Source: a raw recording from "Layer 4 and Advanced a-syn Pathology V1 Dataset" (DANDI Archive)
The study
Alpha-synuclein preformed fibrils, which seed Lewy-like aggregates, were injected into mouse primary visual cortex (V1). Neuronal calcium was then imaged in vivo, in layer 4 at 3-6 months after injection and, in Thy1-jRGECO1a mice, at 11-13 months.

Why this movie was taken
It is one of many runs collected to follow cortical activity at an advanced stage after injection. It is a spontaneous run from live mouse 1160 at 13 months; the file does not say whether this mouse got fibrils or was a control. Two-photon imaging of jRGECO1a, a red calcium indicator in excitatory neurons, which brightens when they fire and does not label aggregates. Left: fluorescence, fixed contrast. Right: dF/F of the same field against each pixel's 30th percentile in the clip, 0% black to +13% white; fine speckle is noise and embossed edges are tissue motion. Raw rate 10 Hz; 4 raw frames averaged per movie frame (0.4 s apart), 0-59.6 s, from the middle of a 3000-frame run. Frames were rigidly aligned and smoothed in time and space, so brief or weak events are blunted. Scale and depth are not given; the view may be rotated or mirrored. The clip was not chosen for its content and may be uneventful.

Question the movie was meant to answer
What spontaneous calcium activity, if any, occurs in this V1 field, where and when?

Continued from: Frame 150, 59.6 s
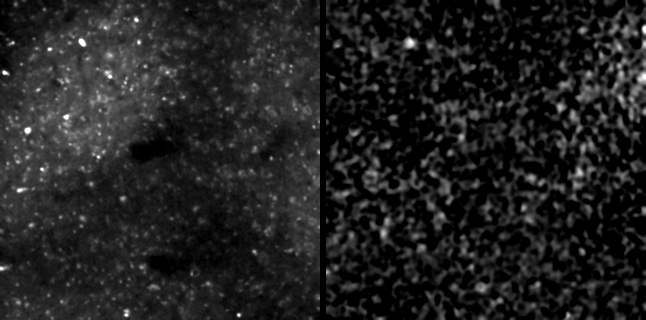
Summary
Excitatory neurons in this V1 field report calcium through jRGECO1a: spikes admit calcium through voltage-gated channels, and pumps and buffers then clear it. Over the minute, the neuropil of dendrites and axons brightened and dimmed repeatedly by 1-4%. Diffuse lifts came near 2.0, 22.4, 26.8, 34.8, 36.8, 38.8, 42.4, 44.0, 48.4 and 55.6 s. The largest was a sustained bout from about 36 to 46 s, peaking near 4% at 42.0-42.4 s, strongest in the right-hand tissue. Lows fell near 17.6, 32.4, 51.6 and 53.6 s. Shared synaptic input could cause the lifts, but depth shift or blood absorption could too. The brain moved near 4.0, 20.8, 28.4, 40.8, 53.6 and 57-59 s, when deposits took on matching hard flecks. No ringed soma gave a clean rise and decay. The best local candidate, at lower left, stepped from baseline to about 11% over its surroundings between 54.8 and 55.6 s and stayed raised to the end. A spot below the right-hand vessel gap, raised from about 28 to 50 s, fluctuated without reaching baseline and became a streak and an edge pair, which suits drifting focus.

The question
The movie answers only partly. It shows no secure somatic calcium transient and no synchronous firing of many somata. Possible activity is of two kinds: diffuse neuropil lifts and the lower-left structure from 55.2 s. The lifts best supported as neural are those at 2.0 s, 32.4-34.8 s and the last climb to 42.4 s, when the calcium-inert deposits did not brighten in step; at 40.0-40.8 s and in the fall to 53.6 s they did, so those changes are probably optical or mechanical. None can be fully separated from depth change. Sparse or single-spike firing could lie beneath the noise and smoothing. Another 13-month run of this mouse shows brief cell-sized rises of 20-30%, so the indicator still reports firing at this age, and this quietness may belong to this field or minute. One mouse of unknown treatment cannot link it to synuclein.

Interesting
1. The neuropil rose and fell over seconds without visible somatic partners. This could be subthreshold or long-range axonal input, or focus and blood changes. In mouse V1, stimulus-independent neuropil fluctuations are coherent across wide areas [PMC5519560]. Confidence that it fluctuated is high; that some lifts were neural, low to moderate. Imaging a calcium-insensitive reference fluorophore, with pupil, running and local field potential recorded, would separate these.

2. Bright compact puncta stayed in place throughout. They are probably lysosomal indicator, known for jRGECO1a [PMC4846379], or lipofuscin, perhaps reflecting age or impaired clearance. I am fairly confident that they are not firing, but unsure of their content. Spectral imaging, then LAMP1 and phospho-synuclein staining in age-matched control and fibril mice, would test this.

3. Neuropil pulses often came about 2 s apart, as at 34.8, 36.8 and 38.8 s, and deposit brightness partly shared that rhythm. Breathing or slow vessel motion is a likely source; rhythmic cortical input is possible. The thin capillary gap in the upper left, by contrast, followed the neuropil hardly more than chance. Confidence in a shared rhythm is low to moderate. Recording respiration, labelling plasma with fluorescent dextran and imaging several planes quickly would settle it.

